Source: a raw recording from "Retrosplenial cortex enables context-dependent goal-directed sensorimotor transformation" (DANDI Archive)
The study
Thirsty head-fixed mice learn to lick for water within 1 s of a 3 ms single-whisker deflection, but only while one of two background noises plays (alternating every 20 trials); licking after a 10 ms tone is always rewarded. Widefield imaging of left dorsal cortex is used to ask how context changes activity between sensation and movement.

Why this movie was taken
It is one of many session recordings, from awake female mouse PB195, a control carrying tdTomato (line inferred; the file says jRGECO1a). Brightness changes reflect blood, movement or stray light, not calcium. One grey panel shows dF/F, black -3.2% to white +6.6%, minus each pixel's 25th percentile in the clip, without haemodynamic, motion or bleaching correction. Anterior is right, lateral up, midline along the bottom; the top right corner is outside the brain and can flicker with movement. Imaging is through the skull; single cells are not resolved. Pixels are 27.8 µm (picture enlarged 2x). Fifteen raw 100 Hz frames are averaged per frame, 0.15 s apart, 0 to 29.85 s. Brown noise (whisker not rewarded): whisker deflection 2.9 s, tone 17.6 s, no-stimulus trial 25.7 s; no lick response recorded in any. Other movements are not listed. No laser is listed.

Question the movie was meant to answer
Without a calcium signal, what brightness changes appear, where and when, and do any align with the stimuli?

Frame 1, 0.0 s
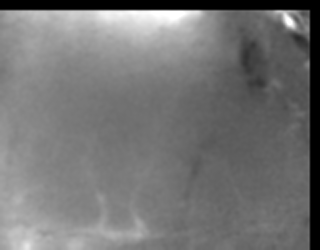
The dorsal cortex of one hemisphere in an awake mouse is being viewed through the skull. Normally, a whisker deflection reaches barrel cortex through brainstem and thalamus, then spreads to whisker motor and frontal areas. The background noise tells the animal whether licking to it will pay. In this control, tdTomato's fluorescence does not depend on calcium, so spiking cannot brighten it directly. Haemoglobin in the overlying and surrounding vessels absorbs its light, however, so active or aroused cortex that dilates its arterioles should usually dim over about a second or more. The whisker and tone trials will test whether such blood or movement signals follow the stimuli.

No stimulus has been delivered yet, but the cortex is not at its baseline. Much of it sits slightly above its own low reference level, most strongly along the lateral edge and posteriorly near the midline. The midline sinus and two veins joining it also stand out as brighter, probably because they hold less light-absorbing blood than later, or because the brain lies slightly displaced. A darker vessel-like streak and a frontolateral patch show that the change is not uniform. Stray light or early bleaching could explain the broad lateral brightness; one frame cannot separate these.

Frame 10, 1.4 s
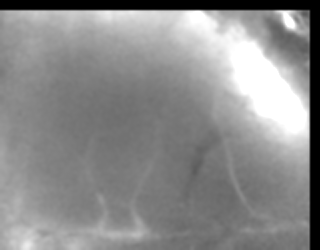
The frontal edge of the hemisphere brightens abruptly, about 1.7 s before the whisker deflection, so the stimulus did not cause it. The dim frontolateral patch fades slowly from 0 to 0.9 s. Between 1.0 and 1.2 s the edge then jumps by more than 4 percentage points, already exceeding the display range, and by 1.4 s the flare spreads along the brain's border. tdTomato cannot report a burst of spikes, and active cortex filling with blood should dim more slowly. A spontaneous movement is therefore the likelier source, perhaps of the face or eye, shifting tissue or letting in stray light; rapid emptying of an edge vein is also possible.

Blood may be changing too. An anterior vein running toward the midline sinus emerges from about 0.5 s and is clear by 0.9 s, before the flare, and the sinus near it then brightens. It probably carries less, or better oxygenated, blood and so absorbs less light, although slight brain displacement could also highlight it. Central cortex, meanwhile, barely changes.

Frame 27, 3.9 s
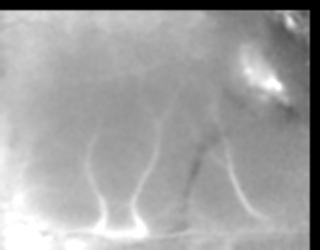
The frontal-edge event recurs without needing the whisker stimulus: the first flare swells again at 1.8–2.0 s, has mostly subsided by 2.4 s, and a second exceeds the display range by 2.6 s, before the 2.9 s deflection. It is widest at 2.9–3.0 s and has mostly subsided by 3.9 s. This repetition fits bouts of spontaneous movement better than a vein emptying. The anterior sinus brightens with the second flare and fades after it, and the broader vessel's dark line slides sideways at 2.9–3.0 s and returns by 3.3 s, so the brain probably shifts briefly. The anterior vein stays bright between flares, suggesting a partly separate blood signal.

Around the deflection, a broad change takes hold. Between 3.0 and 3.15 s the veins, cortex and posterior midline all step brighter as the broader vessel darkens, and by 3.9 s central cortex has gained about 1.5 percentage points. The vessels probably hold less light-absorbing blood, perhaps after movement-related pressure changes. An onset within 0.3 s is early for arteriole dilation, which should also dim tdTomato. No focus singles out barrel cortex: it rises no more than its neighbours, and medial cortex about twice as much. One trial cannot establish a stimulus response.

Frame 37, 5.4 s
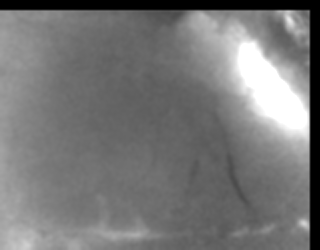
The cortex now loses the brightness it gained after the whisker deflection, probably because blood is refilling its vessels. Brightness holds until 4.3 s, then falls across nearly the whole hemisphere from 4.5 s, with the posterior veins fading alongside it. More haemoglobin would absorb more tdTomato light, and a start about 1.6 s after the deflection is slow enough for arteriole dilation. Its breadth fits arousal or movement better than a barrel-cortex response, and no focus appears there.

The frontal edge behaves differently. It is quiet at 4.2–4.5 s, flares by 4.7 s, shrinks by 5.1 s and flares about as widely again at 5.4 s. Cortex keeps dimming while this flare shrinks, so the two signals are at least partly separate; repeated facial movement remains the likelier cause of the flares.

Between 5.1 and 5.4 s the anterior vein flips from bright to dark and the posterior veins almost vanish. The anterior vein has already lost its bright line by 5.25 s, before the edge flares strongly again, and turns dark as it does. These reversals are symmetrical across each vessel, without the paired bright and dark flanks of a sideways shift. A venous volume or pressure change, or movement in depth, is therefore likelier than sliding tissue.

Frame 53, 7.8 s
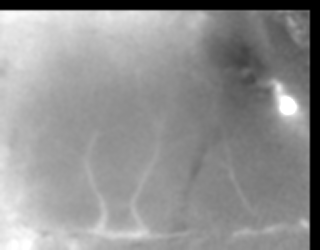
The cortex goes through a slow blood cycle: its vessels first darken, then brighten again. Through 5.8–6.2 s the hemisphere stays dim, while the midline sinus turns dark from its anterior part and a posterior vein joins the anterior one in darkness. At 6.3 s, the dimmest moment, both posterior veins and their sinus junction are dark. Their blood probably absorbs more light, through greater volume or less oxygen. By 7.0 s all three veins have reversed, and by 7.8 s the posterior pair and sinus are clearly bright.

A broader vessel between the anterior and posterior veins instead darkens from 6.5 to 7.4 s, as the cortex brightens. It could be a dilating artery, with better-oxygenated blood draining through the veins, but its identity is uncertain.

The anterior vein stays dark as the frontal flare shrinks, then is bright at 7.0 s when the flare peaks, so the flare does not set its state. Between 7.5 and 7.8 s, however, the flare collapses as the lateral and posterior cortex brightens sharply, which fits movement or stray light. No stimulus occurs here, nearly five seconds after the deflection.

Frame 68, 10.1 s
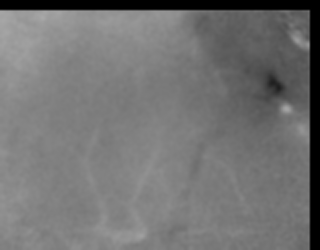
The cortex runs through another blood cycle, this time without a new frontal flare. From 7.8 to 8.6 s the hemisphere dims, most along its lateral and posterior margins, and the posterior veins almost vanish. The anterior vein turns faintly dark by 8.6 s and the anterior sinus by 9.0 s, so their blood probably absorbs more light. The veins re-emerge bright by 9.6 s, more weakly than before, and fade slightly by 10.1 s.

The broader vessel darkens clearly by 9.3 s, slightly ahead of the veins brightening but in step with the cortex. That could be an artery dilating with better-oxygenated blood draining, but a lead of one or two frames is weak evidence, and added blood should dim the cortex. Pressure changes or displacement remain possible.

The frontal flare dwindles to a spot through this cycle, strengthening the case that the two signals are partly separate. A dark patch beside it at 8.4 s fades by 9.3 s and a dark spot is back by 9.6 s, a pairing typical of a shifted edge. No stimulus was delivered, so the vascular change is spontaneous.

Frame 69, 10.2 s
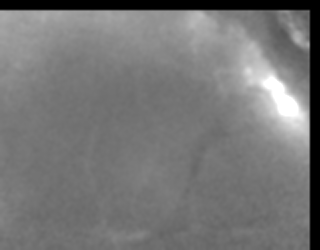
The mouse probably makes another spontaneous movement, because the frontal edge goes from near rest to beyond the display range within a single 0.15 s step. The dark spot beside the remnant reverses to bright and merges with it, while a paler band spreads along the brain's border into frontolateral cortex. That reversal fits tissue shifting across a steep edge, or stray light entering there, and is too fast for arteriole dilation. The last stimulus was over seven seconds ago.

In the same step the posterior veins nearly vanish, the anterior vein disappears and central and medial cortex dims slightly. This only continues a fade that began one frame earlier, at an equal or faster rate, while the edge was still quiet. The flare therefore did not start the loss of vein brightness, although a pressure pulse from the same movement could precede what shows at the edge. The veins fade symmetrically, without the flanks a sideways shift would leave.

The broader vessel stays dark through the jolt, which makes a slower blood signal more likely there.

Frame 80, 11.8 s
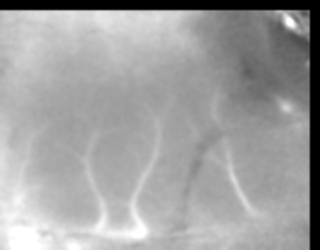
The cortex runs its spontaneous blood cycle again, at its largest so far, with central cortex gaining about 2.5 percentage points between 10.8 and 11.8 s. The frontal flare lasts through 10.5 s and collapses by 10.8 s, as the lateral margin and the corner outside the brain brighten, probably as the movement changes phase. Central cortex dims meanwhile, and the anterior vein is dark at 10.7–11.1 s, probably from fuller or less oxygenated blood. The broader vessel almost disappears by 10.8 s, so my note that it stays dark through the jolt holds only for its first step.

From 11.1 s that vessel darkens again while the anterior vein pales, turning bright by 11.6 s along with the posterior veins and much of the cortex. They change together, so no artery-first order is visible. The anterior sinus goes the other way, dark until about 11.7 s. An artery dilating while fresh blood reaches the veins remains possible. My objection that dilation should dim cortex was too strict: deoxyhaemoglobin absorbs red emission more strongly, so washing it out could brighten tissue and veins. Pressure changes may also contribute. No stimulus preceded this for over seven seconds.

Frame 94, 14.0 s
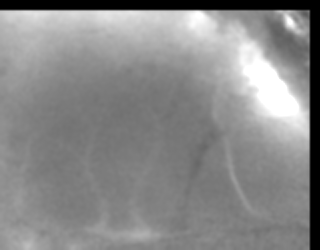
The cortex passes through the dimming half of its blood cycle while the frontal edge stays quiet, so this dimming does not depend on a flare. Brightness holds to 12.2 s, then falls across the hemisphere until 13.2 s, as the posterior veins fade and the anterior vein nearly disappears. Blood volume is probably rising or oxygenation falling.

The anterior sinus lags, brightest at 12.6–12.9 s and dark by 13.7 s. Delayed drainage could explain this, but the segment lies largely ahead of the anterior vein and probably receives blood from other frontal veins.

By 13.7 s the broader vessel darkens again and the anterior vein re-emerges bright, consistent with another round of arterial dilation, though their order is unresolved.

By 14.0 s the frontal edge flares from a dark-spotted rest state, probably another movement. The anterior vein stays bright this time, so displacement does not erase it with every flare. The last stimulus was eleven seconds earlier.

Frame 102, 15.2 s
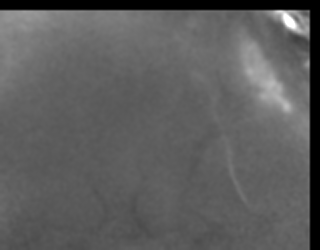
The posterior veins now reverse from bright to dark while the anterior vein stays mostly bright, so drainage does not change uniformly across the hemisphere. The posterior pair and their sinus junction strengthen by 14.1 s and persist at 14.4 s as the cortex dims, almost vanish at 14.6 s, and are dark by 15.0 s. Fuller or less oxygenated blood probably absorbs more tdTomato light there. The broader vessel fades over the same period, so dilation with oxygenated washout may be ending, though that should affect the anterior vein too.

Movement probably adds to this, because the vein steps follow the frontal edge. The flare shrinks beside a dark spot at 14.4 s and returns by 14.6 s, just as the posterior veins vanish, the anterior vein weakens and the anterior sinus flashes bright. It strengthens once more at 15.0 s, when the posterior veins and medial margin darken in one step and the anterior vein is faint and partly dark. The anterior vein recovers as the flare collapses at 15.2 s. Steps this fast and widespread suggest a movement-driven change in venous pressure, or movement in depth. The posterior veins stay faintly dark, favouring a slower blood component. No stimulus falls within this interval.

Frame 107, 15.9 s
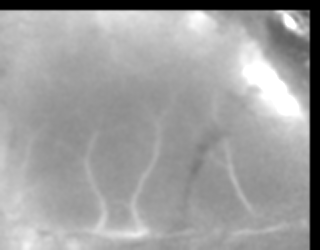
Freshly oxygenated blood probably sweeps through the cortex's veins, its fastest spontaneous surge so far: central cortex gains about 2 percentage points between 15.3 and 15.9 s. The posterior veins lose their darkness by 15.3 s and appear bright at 15.6 s, first along their lateral stretches. By 15.8 s the brightness reaches the sinus junction, the order expected if low-deoxyhaemoglobin blood drains toward the midline, though two 0.15 s steps resolve this poorly. The broader vessel darkens steadily over the same period, which would fit arterial dilation, and the whole hemisphere brightens. A sudden fall in venous pressure, emptying the veins together, could also act this fast.

The frontal edge stays dark until 15.8 s, so a flare cannot have started the surge. It then flares beyond the display range in one step, probably another movement, and the lateral and posterior margins brighten with it. The posterior veins keep brightening through this jolt, so movement at the edge does not erase them every time. The tone is still 1.7 s away.

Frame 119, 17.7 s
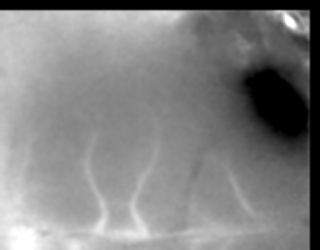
The mouse probably moves its face or body just after the tone. The frontal edge is still brightening in the 0.15 s frame that spans the 17.6 s tone. In the next frame, starting about 0.1 s after it, a broad patch there drops below the display range. This reverses the usual flare and is far too fast and too far forward for arteriole dilation driven by auditory cortex. In other head-fixed mice, tones trigger whisking and whole-body twitches within about 0.1 s (PMC13326863), and such a movement could displace tissue or remove stray light. Still, a weaker darkening there at 16.8–17.1 s and the many spontaneous flares mean one trial cannot prove the tone caused it. No lick was recorded.

The blood surge outlasts the movement that followed its onset. The frontal flare peaks at 16.2 s and collapses by 16.5 s, and the hemisphere dims with it, but the posterior veins stay bright throughout, supporting sustained oxygenated drainage. The anterior vein and sinus fade by 16.8 s, so drainage or displacement again differs by region. The broader vessel stays dark until 17.4 s, then weakens slightly with the edge change.

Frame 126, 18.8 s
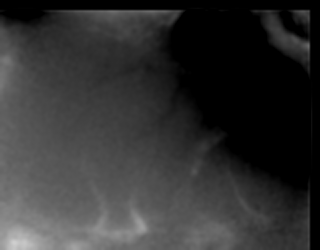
The mouse probably makes a large, sustained movement after the tone, shifting or tilting the brain beneath the skull. The frontal darkening spreads along the border and over frontolateral cortex by 17.9 s, within one 0.15 s step, and keeps widening to nearly 3 mm² below the display range at 18.8 s. Meanwhile the lateral and posteromedial margins brighten, most at 17.9–18.3 s. Such opposite changes at opposing edges fit displacement or altered stray light, not arteriole dilation. Their persistence makes a brief blink or startle insufficient alone; a postural change or struggle is likelier.

The vessels support this. By 18.0 s the broader one swaps its dark line for a bright streak, and the anterior vein then appears longer and more curved, its line displaced sideways.

The hemisphere also dims from 18.0 s, then drops sharply with its margins and veins between 18.6 and 18.8 s. Arousal-driven blood filling may contribute to the gradual part, but the final step probably reflects more movement. This is the largest event so far and follows the tone, though it remains a single trial.

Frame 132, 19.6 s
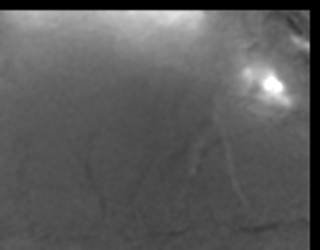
The sustained movement that followed the tone probably ends here, and the brain settles back under the skull. The frontal darkening retreats at 18.9 s and shrinks to one spot at the border by 19.1 s. At 19.5 s a bright patch grows beside that spot, and at 19.6 s it replaces it as a flare, so smaller movements probably resume.

The posterior veins show how fast vessel contrast can change around movement. They almost vanish at 18.9 s, return bright at 19.1–19.2 s with the posteromedial margin, fade by 19.4 s and turn faintly dark by 19.6 s. Arteriole dilation or washout could not switch them that fast; pressure changes from limb movement or forceful breathing could, and the changes lie along the veins themselves rather than shifting them sideways. Vein brightness alone is therefore weaker evidence of oxygenated drainage than I claimed for the surge before the tone.

The broader vessel keeps a weakening bright streak, with a dark flank from 19.1 s, which does suggest a residual sideways shift. The darkening anterior sinus may add slower blood filling, about two seconds after the tone.

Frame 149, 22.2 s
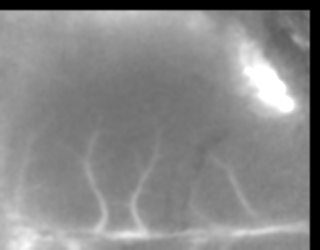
The cortex goes through a large, slow blood cycle after the tone-linked movement, probably filling with light-absorbing blood and then washing it out. The posterior veins turn clearly dark at 19.9 s, and the sinus darkens along more of its length by 20.1 s. A frontal flare exceeds the display range at 20.3 s, probably another movement, and as it collapses the lateral margin falls and the hemisphere reaches its dimmest at 20.6 s, three seconds after the tone. It then brightens to 21.8 s. The anterior vein is already bright; the more anterior of the posterior pair follows at 20.6 s, the sinus by 21.0 s, and the hindmost branches strengthen through 21.8 s. This staggered, second-long rise, with only a modest dark spot growing at the frontal edge, fits oxygenated drainage better than a jolt. Arousal or exertion could drive it, and similar spontaneous cycles mean the tone need not.

Movement returns at 22.1–22.2 s as a flare beyond the display range with a brighter lateral margin, yet the veins persist.

The broader vessel loses its bright streak as the cortex brightens and turns clearly dark only at 22.2 s. It changes with the cortex and after the first veins, which weakens my dilating-artery-first sequence.

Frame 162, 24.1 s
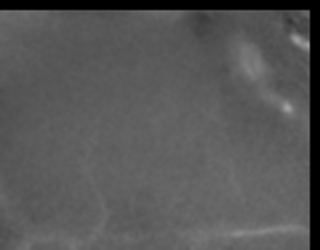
The cortex's washout phase ends, and its veins probably refill with fuller or less oxygenated blood. The anterior vein weakens first and loses its bright line by 23.4 s. The more anterior of the posterior pair nearly vanishes by 23.7–23.9 s, and its neighbour is only a trace at 24.1 s. They brightened in the same order, so drainage may turn over earlier in frontal territories. The anterior sinus stays bright, however, perhaps fed by other frontal veins.

Movement does not set this pace: the frontal flare peaks at 22.5 s and collapses by 23.1 s while the posterior veins persist. At 23.4 s the lateral, posterior and posteromedial margins brighten abruptly, doubling the posteromedial signal, then lose this by 23.7 s as a new flare exceeds the display range. That opposition between margins and frontal edge probably includes displacement or shifting light. The flare shrinks by 24.1 s while the hemisphere keeps dimming, so repeated spontaneous movement is likely. The broader vessel, faint at 22.8–23.1 s, darkens modestly as the veins fade, then pales again by 24.1 s, further weakening its role as the artery driving washout. The tone was over six seconds earlier, and the no-stimulus trial has not begun.

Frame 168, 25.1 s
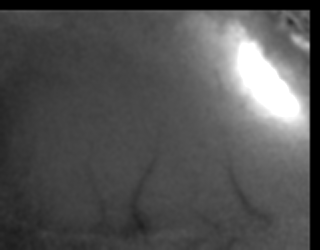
The cortex's vessels probably fill with more light-absorbing blood while the mouse makes another spontaneous movement. Traces of the anterior vein and the hindmost posterior vein survive to 24.3 s and vanish together by 24.4 s, so the anterior vein had regained some brightness and my claim that frontal drainage turned over earlier is weaker than I stated. By 24.6 s the hemisphere has dimmed, and the anterior vein and the more anterior of the posterior pair are dark, with the hindmost vein fainter. The broader vessel does not join them: it is at most a faint bright streak, again opposing the veins.

The frontal edge first drops below the display range at 24.4 s, then flares past it by 24.8 s as the lateral margin briefly brightens. The veins darken before this flare and stay dark through it, weakening only slightly at 24.9 s, so it cannot be their sole cause. Still, their abrupt onset follows the edge's dark phase closely, so a pressure change from the same movement may contribute. The anterior sinus loses its brightness by 25.1 s. The no-stimulus trial has not begun.

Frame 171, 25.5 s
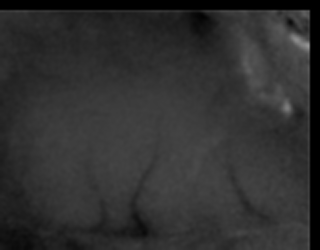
The cortex's veins probably keep filling with blood that absorbs more tdTomato light, because the posterior pair stays dark while the frontal flare dies away. The more anterior of that pair becomes traceable further into lateral cortex, and the sinus where both drain turns clearly dark by 25.5 s. The anterior vein also stays dark, while the broader vessel turns faintly bright. This progression through both the flare and its collapse supports a sustained volume or oxygenation change beneath the movement I suspected at its onset.

The flare stays beyond the display range at 25.2 s, then falls to a small bright spot within 0.3 s, too fast for arteriole constriction. The mouse probably ends a movement, or enters its next phase, as a dark patch opens at the lateral border by 25.5 s. The hemisphere dims too, most at its lateral and posteromedial margins, so displacement or stray light probably adds to blood filling. All of this precedes the no-stimulus trial, which will start from a darkening baseline.

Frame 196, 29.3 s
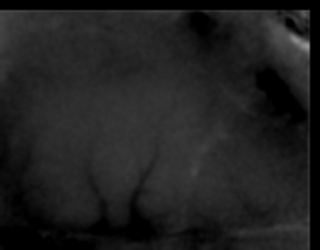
The cortex's posterior veins probably stay filled with more light-absorbing or less oxygenated blood through the no-stimulus trial at 25.7 s. They pale slightly at 26.1 s as the hemisphere brightens, then darken more strongly with their sinus junction by 28.1 s and remain dark at 29.3 s. That persistence across opposite frontal-edge states favours a slow blood component. Bleaching could contribute to the late dimming, but not to the partial recoveries at 26.1 and 28.1–28.7 s.

The mouse probably keeps moving as well. The frontal edge is dark from 25.7 to 26.4 s, exceeds the display range at 26.7 s and again at 27.6–27.8 s, fades by 28.1 s, then falls below range from 28.4 s and widens by 29.3 s. The anterior vein flips from dark to a thin bright line at 28.7 s and fades again by 29.3 s, while the posterior pair stays dark, so drainage or local movement differs there.

The broader vessel shows a bright streak at 25.7 s, 27.3–27.8 s and 29.3 s, when the cortex is dimmest, whether the frontal edge is dark or flaring. It follows the cortex more than the edge. The 29.3 s darkening covers about a tenth of the area of the post-tone one and lacks its bright margins, so it is not the same event.

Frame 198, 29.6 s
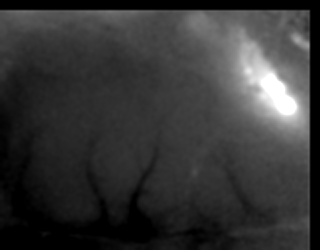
The mouse probably enters another phase of spontaneous movement, while blood in the posterior veins stays strongly light-absorbing. The frontal darkening shrinks at 29.4 s, then flips past the top of the display range by 29.6 s, and the dark spot further back on the lateral border turns bright in the same step. Arterioles cannot reverse absorption that fast, so the whole border probably shifted or stray light entered. This comes nearly four seconds into the no-stimulus trial, showing again that the edge can swing both ways without a tone or whisker deflection.

The posterior pair and their sinus junction remain dark through the reversal, supporting a slow volume or oxygenation change beneath the movement. The anterior vein turns dark by 29.4 s, before the flare, so the flare did not cause it, though the edge was already shifting. The broader vessel's bright streak shortens as the flare appears but keeps most of its brightness, so it still opposes the dark veins; light from the flare may veil the rest.

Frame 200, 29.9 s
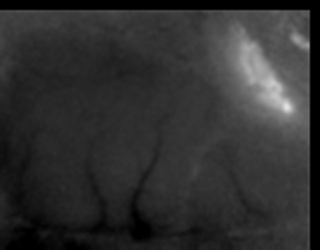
The mouse's movement probably moves into another phase as the clip ends, while the cortical veins stay filled with light-absorbing or less oxygenated blood. The frontal flare holds beyond the display range through 29.7 s, then falls within it by 29.9 s, and the lateral-border spot has already faded. In that last step the posteromedial margin brightens slightly, and the darkness around the sinus junction shrinks to a compact spot. Opposite changes at opposing edges again fit displacement or shifting light, so I overstated the junction's broad darkness as a blood signal. The posterior pair and anterior vein keep their dark lines throughout, so a slower vascular component remains likely. The broader vessel stays faintly bright, hardly changing as the flare falls, and so still opposes the veins.

Overall, tdTomato shows spontaneous blood-like cycles and frequent movement signals without calcium. Changes follow the whisker deflection and tone, but similar vascular cycles and edge swings occur without either, so single trials cannot establish stimulus responses.

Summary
In awake cortex, arousal and movement change blood volume and oxygenation. Haemoglobin absorbs tdTomato's light, so these changes alter brightness without any calcium signal. Movement adds tissue displacement and stray light.

Two largely separate processes ran throughout; frontal-edge and posterior-vein brightness were essentially uncorrelated. The hemisphere and the veins draining to the midline sinus brightened and dimmed over seconds: bright near 3.9, 7.7, 12.0, 16.1 and 22.2 s, dim near 6.3, 10.5, 13.2, 15.2, 18.9, 20.6 and 24.6 s. Oxygenated blood washing through, then fuller or less oxygenated vessels, is the likely cause. Some vein changes took only 0.15–0.3 s, which fits pressure changes or movement in depth better; they were symmetrical across each vein, so sideways shifts explain little. After the tone the cortex settled lower, and the posterior veins stayed dark from about 24.6 s to the end. Central cortex showed no decline before the tone, so bleaching is an unlikely main cause; in other work veins distend slowly over tens of seconds with sustained movement (PMC8802326).

The frontal edge meanwhile flared and collapsed within 0.15–0.3 s, as at 1.2, 2.6, 5.4, 10.2, 15.9 and 26.7 s, probably with face, eye or body movement. Its largest darkening, 17.7–18.9 s, followed the tone and came with brighter lateral and posteromedial margins, as if the brain shifted.

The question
The movie answers the first part clearly: without calcium, hemisphere-wide cycles, vessel contrast reversals and abrupt frontal-edge changes fill the clip, often spanning several percent. It answers alignment only partly. Cortex and veins stepped brighter about 0.25 s after the whisker deflection and rose until 3.9 s, but with no barrel-cortex focus. Comparable rises came unprompted near 7.7 and 11.8 s, and two whisker trials in another clip of this mouse showed no such rise. The edge flare at 2.6 s preceded the deflection. The darkening that began within about 0.1–0.25 s of the tone is the best candidate for a stimulus-linked change. Yet that other clip shows two large darkenings with the same bright margins, one as large, neither near a tone and both over two seconds after a whisker deflection. One trial of each type cannot separate response from coincidence.

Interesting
First, the broader vessel opposes the cortex and usually the posterior veins: dark beside bright veins at 10.1 and 15.9 s, bright beside dark veins at 27.5 and 29.9 s. Its contrast mirrored central cortex closely (correlation about −0.9), with no measurable lag, and it opposed the veins in the other clip too. It could be an artery whose dilation washes out deoxyhaemoglobin. I am moderately sure of the opposition, less of the identity, because no artery-first order was resolved and the line shifted sideways near 3.0 and after 18 s. Two-wavelength reflectance with motion registration, or an arterial dye, would test this.

Second, the anterior sinus often departs from the posterior veins, dark at 11.4 s as they brighten and bright at 24.1 s as they nearly vanish. Separate frontal tributaries could explain it. I am moderately sure of the difference, less of the cause; speckle flow imaging could map the drainage.

Third, the earlier bright phases recur roughly every 4 s, about 0.23 Hz. This lies at the fast end of the 0.05–0.25 Hz vasomotion range studied in awake mice, whose strongest peak was near 0.1 Hz (PMC12361817). They could follow vasomotion, arousal, exertion or pressure changes, or aliased breathing. Confidence is low with so few cycles; pupil, face and respiration recordings plus the raw 100 Hz frames would decide.

